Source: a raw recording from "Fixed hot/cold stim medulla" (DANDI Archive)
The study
The authors ask how neurons of the medulla represent hot and cold. Live larval zebrafish are imaged while the water flowing past them is warmed and cooled; optical planes are recorded one after another, each during its own run of the same roughly 18 min sequence.

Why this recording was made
It is one plane (index 2) of fish 94, 5 days post fertilisation, nac -/-; Elavl3-H2B:GCaMP6s, not chosen for what it shows. The plane is aimed at the medulla but may include neighbouring regions. Each small spot is a neuronal nucleus, brighter when its neuron is active. One grey panel, 0-1068 s, 171 frames, each a 6.3 s average, so faster changes are blurred; 0.893 µm per pixel. Contrast is fixed; motion and bleaching are uncorrected, focus may drift, speckle is photon noise, and the view may be rotated or mirrored. Approximate water temperature: 24.8 °C at start; cools to 19.3 (33-81 s); back to 24.8 by 107 s; warms in steps from 140 s, with a slight dip, to 33.1 at 230 s; cools to 19.3 (327-417 s); 24.4 by 545 s; 31.0 by 667 s; 25.7 by 813 s; 19.1 by 926 s; 27.3 by 1009 s; 25.3 by 1054 s; 28.0 at end.

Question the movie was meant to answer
Does nuclear fluorescence change with water temperature or its direction of change, and if so, in which cells and when?

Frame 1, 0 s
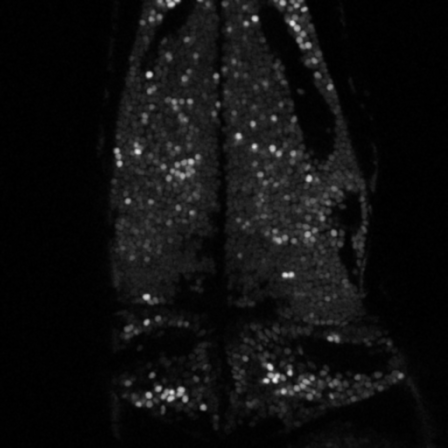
The larval hindbrain turns skin temperature into swimming commands. In earlier larval zebrafish work, trigeminal neurons carry heat signals into the hindbrain, where some cells follow temperature itself and others its rate of change, and these signals shape swimming and turning. Here the medulla is about to receive cooling first, then warming, so cells tracking cold, heat or the change itself should separate by when they brighten. H2B ties GCaMP6s to the nucleus, so each spot reports one neuron's calcium, slowly and smoothed.

Two halves packed with neurons flank a dark midline and taper toward what is probably the spinal end. At the broad end, beyond a cell-poor gap that is probably the fourth ventricle, lies a transverse plate with a nucleus-free band on each side. In this shallow, dorsal plane that is most likely the cerebellum, with the band as its molecular layer, where granule-cell axons meet Purkinje-cell dendrites (PMC4599943). The halves do not match, probably because the plane is tilted, so left-right differences need caution.

At 24.8 °C, before any cooling, most neurons are dim, while scattered cells, a cluster in one hindbrain half and groups in the probable cerebellum are bright. They may be spontaneously active, or simply hold more indicator or resting calcium; one frame cannot distinguish these, nor show temperature tuning.

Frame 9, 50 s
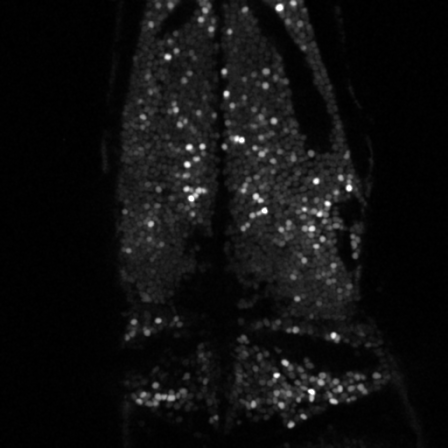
Cooling began about 17 s ago, and part of the hindbrain is probably beginning to respond. Two neighbouring neurons in the tapering half beside the long nucleus-free zone were dim at 25-31 s but are clearly brighter at 44 and 50 s. Several nuclei in the broad lateral hindbrain of the same half also brighten, as do a few near the midline in the opposite half, while one neuron of a short medial row fades. This mixed response could mean that cooling excites some cells and withdraws drive from others, but spontaneous or swim-related activity could look the same in a single trial. Because nuclear calcium lags firing, these cells cannot yet be assigned to cold itself or to falling temperature.

Most of the large rearrangement since 0 s came before cooling, as the tissue moved and different nuclei entered the plane. The first frame is therefore a poor same-cell baseline, and 25-31 s serves better. Many bright neurons, including the midline pair, were already bright then and so are not cold-evoked.

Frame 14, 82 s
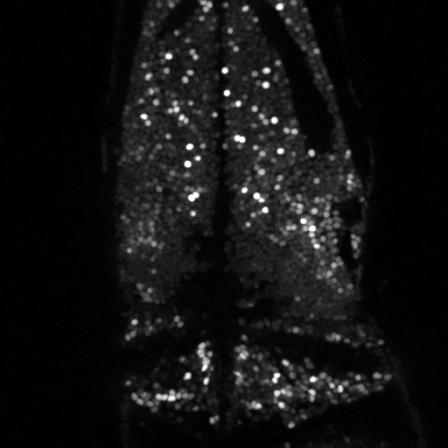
By the cold end of the first ramp, more neurons have become active in both hindbrain halves, as would be expected if the cooling signal spreads through the medulla. The broad lateral populations brighten gradually from about 50-57 s, strongly on one side and more weakly at a matching level on the other. That near-symmetry and steady growth favour a shared sensory drive over isolated spontaneous firing. The two neurons beside the long nucleus-free zone stay bright.

Two columns of neurons flanking the midline, in the probable cerebellum, behave differently: they stay weak until 63 s, rise together by 69-75 s, then hold. One becomes over ten times brighter than before cooling and its partner about four times. They sit where granule cells of the rostromedial cerebellar lobes would be expected, but their type is a guess. Shared input crossing a threshold could explain the late rise, as could a swim or arousal change. Many scattered cells in the tapering hindbrain join mostly by 75-82 s, while several of the short medial row fade, perhaps through inhibition or a slight focus shift.

Temperature fell throughout, so cold and cooling remain confounded; rewarming should help separate them, allowing for slow nuclear decay.

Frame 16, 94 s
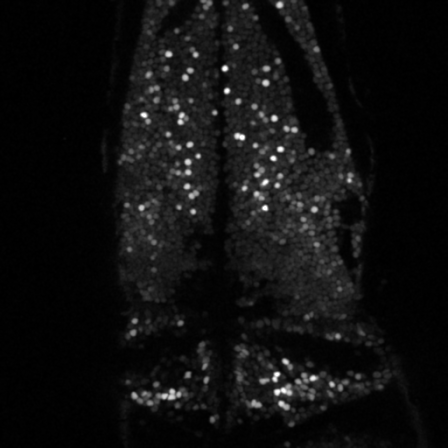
As rewarming begins, the broad lateral hindbrain populations lose their drive: they dim clearly by 88 s and much further by 94 s, most strongly on the long nucleus-free-zone side, while their nuclei remain visible. Because nuclear calcium decays slowly, input probably dropped promptly. The water is still only about 22 °C, so this leans toward falling temperature as the stimulus. However, a cold threshold near that level could also explain it, since these cells began brightening at a similar temperature on the way down. The midline columns in the probable cerebellum fade too, suggesting a shared input or state change. The pair beside the long nucleus-free zone stays bright, so it has either more sustained activity or slower decay.

By 94 s, several medial hindbrain neurons that were dim at 82 s light up at similar levels in both halves. They may respond to rising temperature, rebound after inhibition, or accompany a swim. A slight tissue shift may have swapped some nuclei; the coming warming steps offer a test.

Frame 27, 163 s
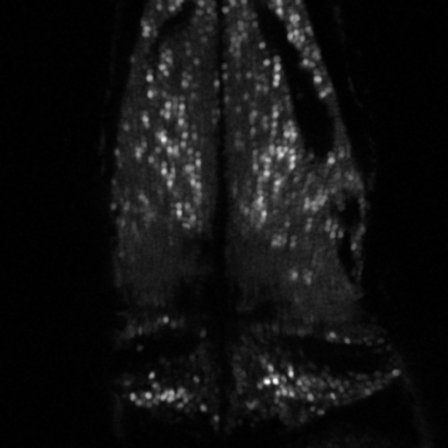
Early in the warming steps, the fish probably swims or struggles: at 163 s the nuclei smear along the body axis and repeat in short chains, so the brain moved within this average. Many nuclei are bright in both medial hindbrain bands and in the outer strip beyond the long nucleus-free zone, which was largely dim at 151 s. Motor and heat drive could both contribute, but duplicated nuclei and a shifted plane prevent counting or matching cells.

Before this, the medial neurons that lit at 94 s had mostly faded in one half by 107 s, as rewarming ended, while many in the other half stayed bright. A brief rebound, swim signal or tissue shift fits that half better than warmth tuning. The pair beside the nucleus-free zone dims through 126 s, then partly recovers by 151 s, weakening a purely cold-driven reading. Several medial neurons also brighten by 151 s, before the obvious movement, making them candidates for early warming responses.

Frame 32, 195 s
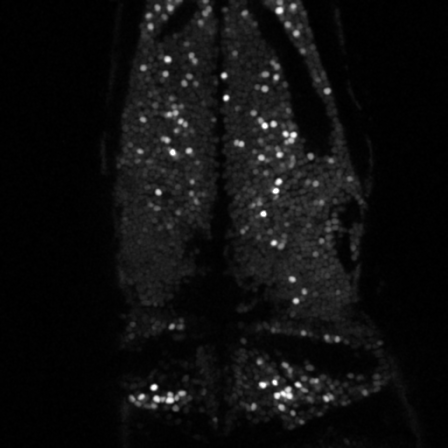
The burst of activity around the movement subsides while the water, at nearly 30 °C by 169 s, slips back slightly to 28.8 °C. Much of it was probably a brief motor, arousal or heat-onset response, although a response to rising temperature would also end here. At 170 s the tissue is sharp again and many hindbrain neurons are still bright in both halves. By 176 s most of the scattered ones have dimmed, especially medial and lateral cells in the half opposite the long nucleus-free zone. Landmark cells such as the midline pair stay bright, but the surrounding texture still changes between frames, so a shifting plane contributes to some losses. The outer strip has largely faded by 170-176 s.

A sparser set then holds nearly steady to 195 s. It includes the pair beside the nucleus-free zone, further weakening a cold-driven reading, though sustained activity unrelated to temperature would look the same. Two adjacent neurons near the midline in that half do something different: faint at 170-176 s, they brighten by 182 s and persist. They were also bright throughout the first cooling, so this is a recovery, possibly of the plane, and not good evidence for warmth.

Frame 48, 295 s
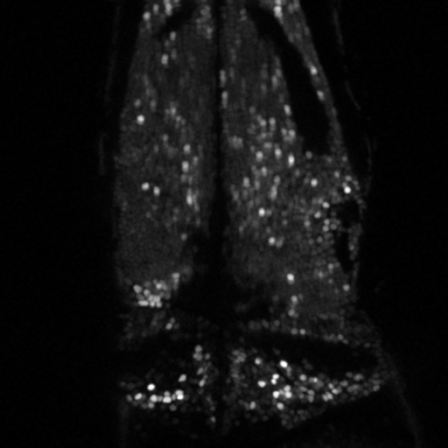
Just after heating stops, a compact neuron group at the broad end of the hindbrain switches on together, in the half opposite the long nucleus-free zone. Quiet through 226 s, it is faint at 239-245 s, bright by 264 s and sustained at 295 s. The midline columns in the probable cerebellum also return, but weakly, from about 245-264 s. The water peaked at 33.1 °C at 230 s and is still near 32 °C through this period, so cold cannot drive either response. The end of warming, the very slow fall that follows, or prolonged heat could each do so.

The tissue plane also shifts between about 233 and 257 s, which could bring new cells into view. At 195 s, though, the tissue beside the group looked about as similar to its later state and the group was dark, so most of the rise is probably calcium.

Near peak heat (214-226 s), many scattered neurons were active in both halves, and most fade by 276 s although the water stays hot. They may carry warming signals that adapt, but movement at 214 s adds motor drive and shifts the plane. The adjacent near-midline pair fluctuates without following the heat. Movement at 295 s limits single-cell comparisons.

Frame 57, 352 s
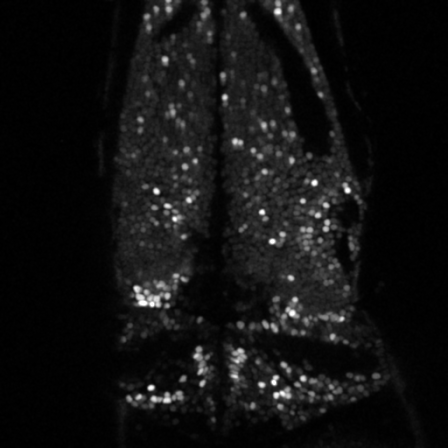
Falling temperature now drives activity in the probable cerebellum and hindbrain. Cooling starts at 327 s from 31.3 °C, after a hot stretch in which the compact group had changed little since 276 s. The midline columns strengthen on both sides by 339-352 s, and several broad lateral neurons on the long nucleus-free-zone side brighten by 352 s. Both populations also rose in the first cooling, so their return favours a temperature-related drive over chance firing. The water is still about 28 °C at 352 s, warmer than at the start of the recording when the columns were dark, so the fall itself, and not cold, is the likely stimulus.

The compact group brightens again on the ramp. A smaller group at a similar level in the other half, with a row along the cell-poor boundary, joins mainly by 339-352 s. These may be counterparts sampled unequally by the tilted plane.

Many medial neurons in the tapering half fluctuate and are dimmer by 352 s, more like intermittent motor or state activity than steady cold coding.

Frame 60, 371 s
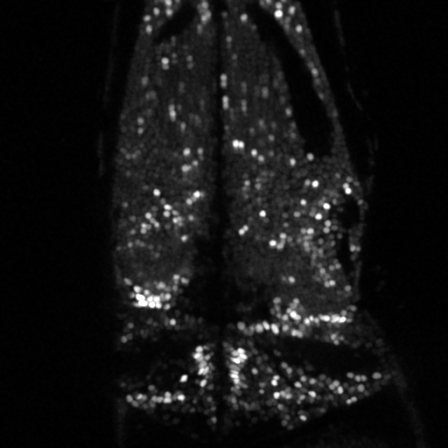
Drive from falling temperature keeps building at the broad end of the hindbrain, now mostly by strengthening populations already recruited. In the half with the long nucleus-free zone, the row along the cell-poor boundary brightens at each step from 352 to 371 s, rising more than the small cluster beside it. The compact group and the paired midline columns gain more modestly. These groups lie in or beside the probable cerebellum, so they may share a temperature or arousal input. The water is only down to about 25.4 °C, still above the 24.8 °C at which all of them were quiet before the first cooling. Absolute cold therefore cannot explain their onset; falling temperature, perhaps enhanced by the preceding heat, can.

Broad lateral neurons nearer the boundary also brighten in the same half, and several at a similar level in the opposite half appear by 364-371 s, resembling the two-sided response to the first cooling.

By 364 s the tapering hindbrain nuclei stretch along the body axis, probably from a movement. Changes there, and some new cells opposite, are therefore uncertain, but the boundary row stays sharp and in place, so its rise probably reflects calcium.

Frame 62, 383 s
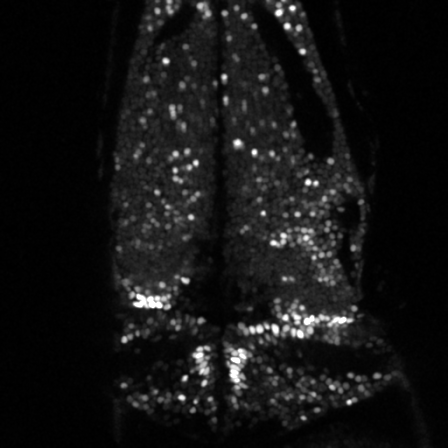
The populations near the hindbrain-cerebellum boundary hold and extend their activity as the water falls through about 24 °C, while other bright neurons drop out. The midline columns in the probable cerebellum and the boundary row strengthen through 377 and 383 s, and faint nuclei along the boundary in the opposite half begin to join them. This supports bilateral counterparts sharing an input, sampled unevenly by the tilted plane. The compact group stays bright, which fits sustained drive, although slow nuclear calcium decay would help. Scattered cerebellar clusters beside the columns do the opposite: by 377-383 s they have fallen to about half their level at the start of the ramp. That argues against uniform optical gain or general arousal, and suggests that cooling silences some neighbours while exciting others, though a drifting plane may contribute.

The opposite-half lateral neurons that appeared by 371 s dim progressively by 383 s, so their place in a two-sided cooling response is uncertain. Some outer lateral cells fade on the other side too, while a band nearer the midline brightens there. Brief firing could explain this, but the hindbrain nuclei sharpen at 377 s and an adjacent near-midline pair appears as one spot by 383 s, so a shifted plane probably contributes.

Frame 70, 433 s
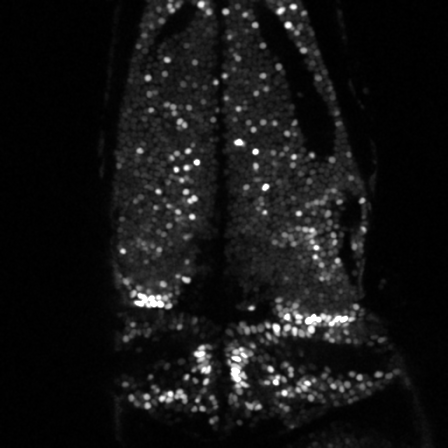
As cooling ends and the water settles near 18.7 °C, the cooling-driven populations start to separate. The midline columns and boundary row peak around 402-408 s, and the medial part of the row, with its faint opposite-half partners, dims by 427-433 s, while the lateral row and compact group stay bright. The columns weaken only slightly. No warming has begun, so the early faders are losing their drive because the fall has stopped or because they adapt; the others need a sustained cold input or have slower calcium decay, and near-maximal brightness could hide a small fall.

The broad lateral hindbrain stays mostly active, although some cells dim by 427-433 s and its medial band weakens from about 402 s. Adaptation is possible, though movement around 390 s and the sharper plane by 402 s complicate comparison.

Other neurons become more active: one in the cell-poor zone rises gradually to a peak near 415-427 s, and the cerebellar clusters beside the columns, low through most of the ramp, recover from about 402 s and strengthen by 427 s. Both begin during cooling, so neither is a warming response.

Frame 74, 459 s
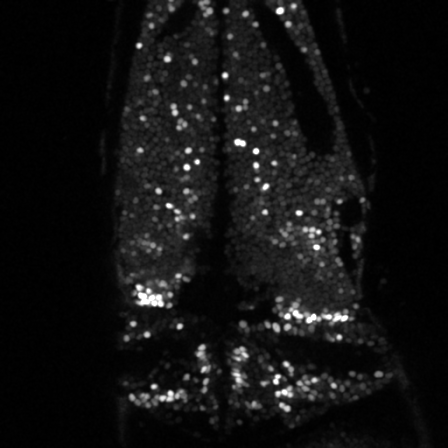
With the water held near 18.7 °C, several cooling-driven populations lose activity while others hold, so cells that respond to the fall separate from cells that follow cold. Both midline columns in the probable cerebellum dim steadily from 440 to 459 s, and the medial boundary row fades too, its most medial cells first. The lateral row on the hindbrain side and the compact group in the other half stay bright. Temperature is constant, so the fading means lost drive or adaptation; slower calcium decay or near-maximal brightness could still hide a small fall in the others.

The neuron in the cell-poor zone has dropped sharply by 459 s; rising late in the ramp and falling during the hold, it too behaves as an adapting cooling cell. The outermost broad lateral neurons also fade further.

Meanwhile, clusters beside the columns keep gaining bright members and now exceed their level before the ramp. Having dipped while temperature fell, they seem to prefer steady cold. Two neurons along the hindbrain midline also brighten by 452 s, but the near-midline pair separates again by then, suggesting a small plane shift that may have brought them into view.

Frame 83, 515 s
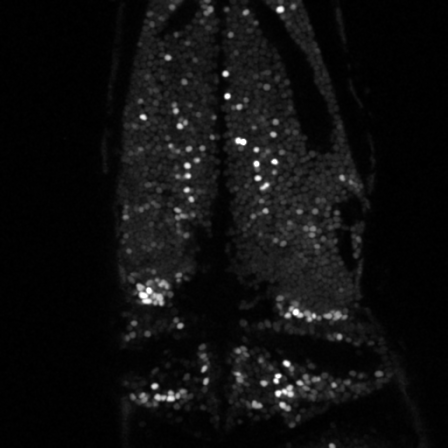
Adaptation continues through the cold hold until 503 s, and the first 12 s of rewarming then begin to switch off what remains. By 490-503 s, still near 18.7 °C, the medial boundary row and both midline columns have fallen to roughly 40-50% of their peak brightness, whereas the lateral row keeps about 80%, the compact group about 90%, and the lateral hindbrain neurons beside the long nucleus-free zone most of theirs. The last three therefore carry a sustained signal: they stay bright for more than 80 s at constant cold, too long for nuclear calcium decay alone, so cool water or a lasting state change keeps them firing.

By 515 s, at only about 20 °C, the lateral row and lateral hindbrain neurons drop sharply and the compact group begins to dim. A cold threshold near 19-20 °C or the onset of warming could do this. The cerebellar clusters beside the columns, brightest late in the hold, start to fall as well. The midline pair stays bright, so this is not a general dimming.

Many scattered hindbrain neurons also fade, but a short medial row opposite and a few lateral-edge cells are bright at 496-515 s. Some precede the warming, and a slight plane shift may contribute.

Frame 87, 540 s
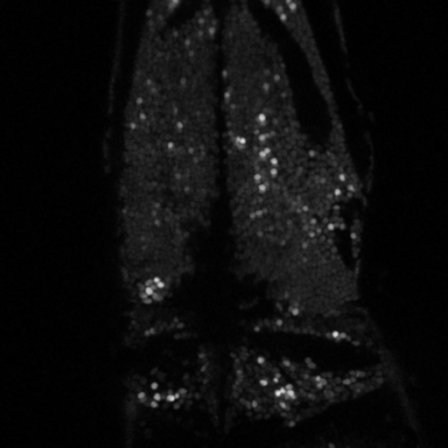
Rewarming withdraws the drive that kept the compact group and lateral row active, as the water climbs from about 20 to 23.7 °C. The row falls fastest, half gone by about 512 s and mostly dim by 528 s with one medial cell outlasting it, while the compact group passes half its brightness near 521-528 s, declines cell by cell and keeps a bright core. Both had held through the steady cold and fell within about 20 s of warming, so this fits dependence on cold, or active suppression by warming, with the groups differing in threshold or calcium decay. The midline columns are now nearly dark.

The short medial row in the opposite half fades from 521 s while warming continues, so a warming response there looks unlikely. The midline pair also dims by 534 s, but the near-midline adjacent pair stays bright until then, arguing against a uniform loss of signal.

By 540 s several lateral-edge neurons and a medial cell are bright, perhaps from swim-related drive or warming, but the hindbrain blurs and shifts then, so different cells may have entered the plane. One lateral boundary neuron brightened before this, by 534 s.

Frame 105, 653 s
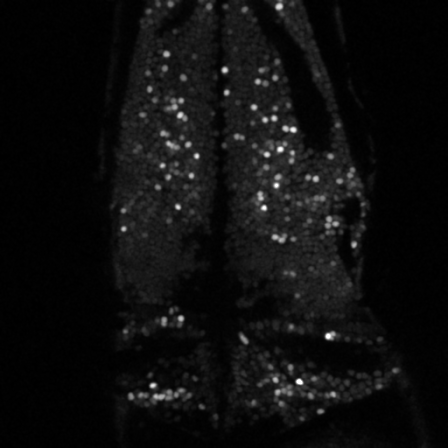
The last cooling-associated activity dies away at a steady 24.8 °C, and the second warming, from 627 s, coincides with a much broader hindbrain activation by 653 s. The compact group fades unevenly after 540 s and is almost dark by 635 s, and the midline columns stay dark. Because the water sits at its starting level for most of this time, the slow fade is probably an after-effect of the cold response, or decaying calcium, and not a reading of the current temperature.

A few neurons do the opposite while the plane stays fairly stable. One lateral-edge hindbrain neuron in the compact group's half is unseen at 559 s, appears by 571-578 s and is bright through 635 s; a few boundary neurons in that half brighten from about 584-609 s and last to 653 s. All start during the plateau, so warming did not trigger them; a rebound after cold or spontaneous activity is likelier.

Many medial neurons, including apparently the short medial row, are active by 559 s but barely grow through 635 s. By 653 s, at about 29 °C, a different, brighter set fills both halves. Heat or escape-related motor drive could recruit it, but the tissue shifts between 641 and 653 s, so newly sampled cells probably contribute.

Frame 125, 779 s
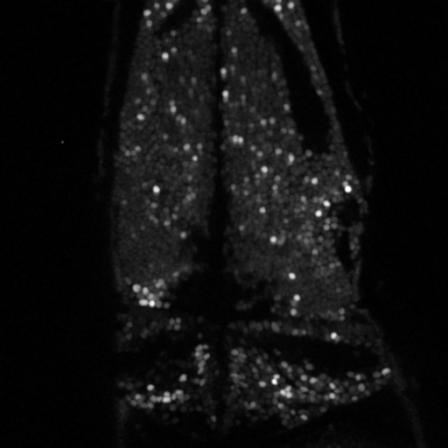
Heat first sustains a scattered medial hindbrain population, and the renewed cooling from 741 s then hands activity to the cooling-associated groups. Medial neurons stay bright in both halves through the 31 °C plateau (667-741 s), with more recruited beside the long nucleus-free zone by 697 s, then fade substantially by 760-779 s. The earlier heat peak had a similar sequence, favouring heat-related drive, sensory or motor, although the plane shifts at both times.

The compact broad-end group has one or two active cells at 710-735 s, while the water is still hot and steady, then gains several at 760 s and forms a bright cluster at 779 s. The midline columns in the probable cerebellum reappear from about 754 s. The water is near 30 °C at 760 s and 28 °C at 779 s, well above the roughly 20-22 °C at which the compact group shut off on the last rewarming. No single temperature threshold fits both, so falling temperature, probably with recent heat, explains the onset, while cold helps sustain the activity once it is on.

The near-midline pair is dim on the plateau and returns on cooling, but plane shifts could cause this. Nuclei stretched along the body axis at 779 s limit single-cell comparisons, though the groups' return began earlier.

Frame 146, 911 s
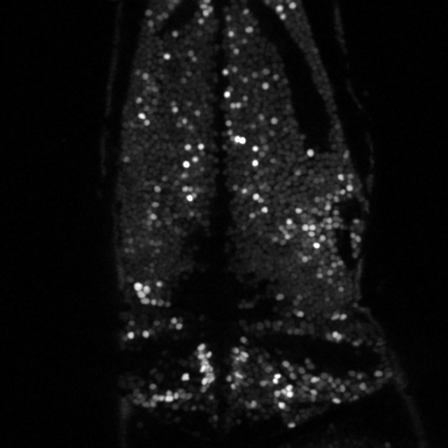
The cooling-associated groups respond in two waves, each during a steep fall in temperature, so low temperature alone cannot be driving them. The midline columns, boundary row and lateral row brighten together and peak at 804-810 s, at about 26 °C, and the compact group gains bright cells. From 813 s the water only drifts from 25.7 to 24.2 °C, and all of them weaken although it is getting colder: the rows are mostly dim by 867 s, the columns have lost half or more of their brightness, and the compact group keeps a smaller bright core. That fits sensitivity to the rate of cooling, with some adaptation.

Steep cooling resumes at 877 s, and the second wave is selective. Lateral hindbrain neurons below the long nucleus-free zone strengthen by 892 s. By 905-911 s, near 21 °C, the columns return, most strongly on the compact-group side, the compact group brightens again, and the scattered cerebellar clusters, at their dimmest around 873 s, have doubled. The rows have barely begun to follow, so they may need a larger or longer fall, or a recent hot period.

Many medial neurons also brighten at 911 s, so swim-related drive or a sharper plane could contribute, but the dim rows argue against uniform gain.

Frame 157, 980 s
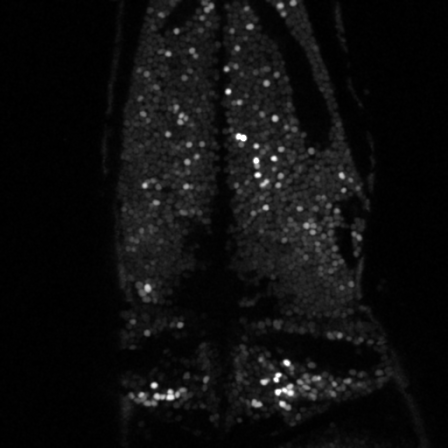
The late cold response peaks and then fades while the water is still cold. Cooling ends at 19.1 °C at 926 s and the water stays near 18.5 °C until 974 s. The compact group gains bright cells until about 930-936 s, and the outer cells of the lateral row finally join at 923-942 s. The midline column on the compact group's side weakens from 917-924 s and its partner from about 936-942 s. All then fall during the hold: by about 970 s both columns and the row are nearly dark and the compact group is down to one or two cells. Real rewarming has hardly begun by 980 s, at about 19 °C, so loss of the falling-temperature drive, or adaptation, must explain this.

During the earlier cold hold, the compact group and row stayed bright for over 80 s. That hold followed a 12 °C fall from 31 °C, whereas this one followed about 5 °C from 24 °C, so the size of the fall or recent heat may set how long they fire; slow tissue drift may contribute. Lateral hindbrain neurons also fade from about 942 s.

The cerebellar clusters peak near 949 s and stay bright, again strongest in steady cold and arguing against general dimming. Several medial neurons on the long nucleus-free-zone side brighten by 980 s, when warming has barely started, so swim-related drive or a slight tissue shift could explain them.

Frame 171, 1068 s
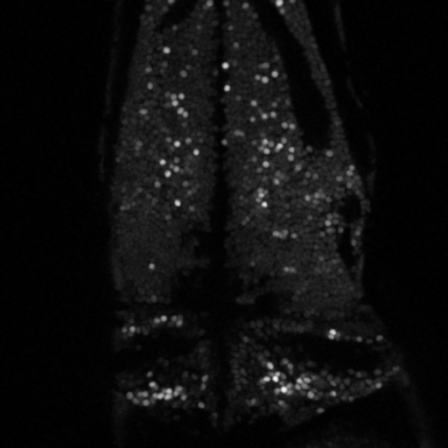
Fast rewarming, from about 19 to 27.3 °C by 1009 s, shuts off the remaining cold-associated activity. The last cell of the compact group and most broad lateral neurons on the long nucleus-free-zone side have dimmed by 993 s. The cerebellar clusters beside the columns lose nearly half their brightness by 999 s. They also fell on the previous rewarming from cold, which supports a preference for steady cold, although they stay moderately bright. One lateral hindbrain neuron near the boundary does the opposite, lighting by 986-993 s and fading by 1011 s, a single-trial candidate for fast warming.

Boundary neurons in the compact group's half brighten from about 1024 s, at a steady 27.8 °C, and persist to 1068 s through the small cooling to 25.3 °C. The same strip was also active in cold periods, so it is not selective for warmth.

During that dip (1027-1054 s), several far-lateral neurons opposite brighten abruptly by 1037 s, peak around 1043-1049 s and weaken by 1068 s. A response to falling temperature fits, but so does swim-related drive, because the hindbrain visibly moves at 1037 s.

The near-midline pair and medial string are faint by 1005-1011 s as surrounding nuclei change, and the pair faintly reappears at 1055 s. Warming probably displaces the plane, so the pair's dimness near peak heat says little about tuning. The scattered medial cells at 1068 s carry the same uncertainty.

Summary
Neurons of the larval hindbrain and probable cerebellum convert thermal input into activity, which H2B-GCaMP6s reports slowly. During the first cooling (33-81 s), broad lateral hindbrain neurons brightened in both halves and the midline columns of the probable cerebellum joined by 69 s; columns and the stronger lateral side had dimmed with rewarming by about 100 s. Warming to 33 °C brought scattered medial activity (163-226 s), partly alongside movement. A compact group at the broad end of the hindbrain switched on at 239-264 s, just after heating stopped and still near 32 °C. The long cooling ramp (327-417 s) then strongly recruited it, the columns and the boundary rows, peaking around 402-408 s. With the water held near 18.7 °C to 503 s, the medial row and columns faded to about 40-50% of peak, while the lateral row, compact group and lateral hindbrain held until rewarming switched them off (509-530 s). The second heating brought back medial activity (653-697 s). Cooling recalled columns, rows and compact group by 779-810 s; they weakened as cooling slowed (813-877 s), returned unequally as it resumed (892-942 s), and faded during the last cold hold.

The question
Yes for cooling, only weakly for warming. The midline columns respond most clearly, and to falling temperature more than to cold: they were active at 69-82, 333-410, 760-810 and 905-940 s, began near 28-30 °C on the two ramps from heat, and faded at constant cold. The medial boundary row behaves similarly in the long ramp and at 804-810 s. The compact group, lateral row and lateral hindbrain add a sustained component, lasting over 80 s at 18.7 °C and falling within about 20 s of rewarming; yet they too weakened when cooling slowed at 813-877 s. Scattered cerebellar clusters differ again: they dipped during the long ramp, were brightest in steady cold (about 450-503 and 930-975 s) and fell on rewarming. Neither temperature nor direction alone suffices. Warmth coding is unproven: scattered medial cells in hot water coincide with movement and plane shifts, and the boundary and lateral-edge candidates (571-653, 1024-1068 s) began at steady temperatures.

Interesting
1. The compact group rose only weakly in the first cooling from 24.8 to 19.3 °C, yet responded strongly to a similar late cooling from 24.2 °C after two hot periods. Thermal history may sensitise it, or it may signal relief from heat. Moderate confidence, since the plane moved, although tissue in comparable positions showed the group bright later. Test: repeat identical cooling ramps with and without preceding heat, in random order.

2. At constant 18.7 °C, the columns and medial row adapt while the lateral row and compact group persist. They probably filter temperature differently, as rate and level signals. Moderate confidence: persistence was much shorter in the last hold, and saturation, calcium decay and arousal could contribute. Columns in a neighbouring plane of this fish also faded during the long hold, and lateral hindbrain neurons in another larva stayed bright until rewarming. Test: combine faster cytosolic imaging with tail recording, steps and ramps, then silence trigeminal input.

3. Similar medial constellations appear at 195, 653 and 1068 s, all in warm water, and differ from those at 0 and 383 s. This could be a repeatable warm or motor ensemble, or a temperature-driven plane shift bringing the same cells into view. Low confidence in coding, because the tissue shifts with temperature throughout. Test: volumetric imaging with a calcium-insensitive nuclear marker.

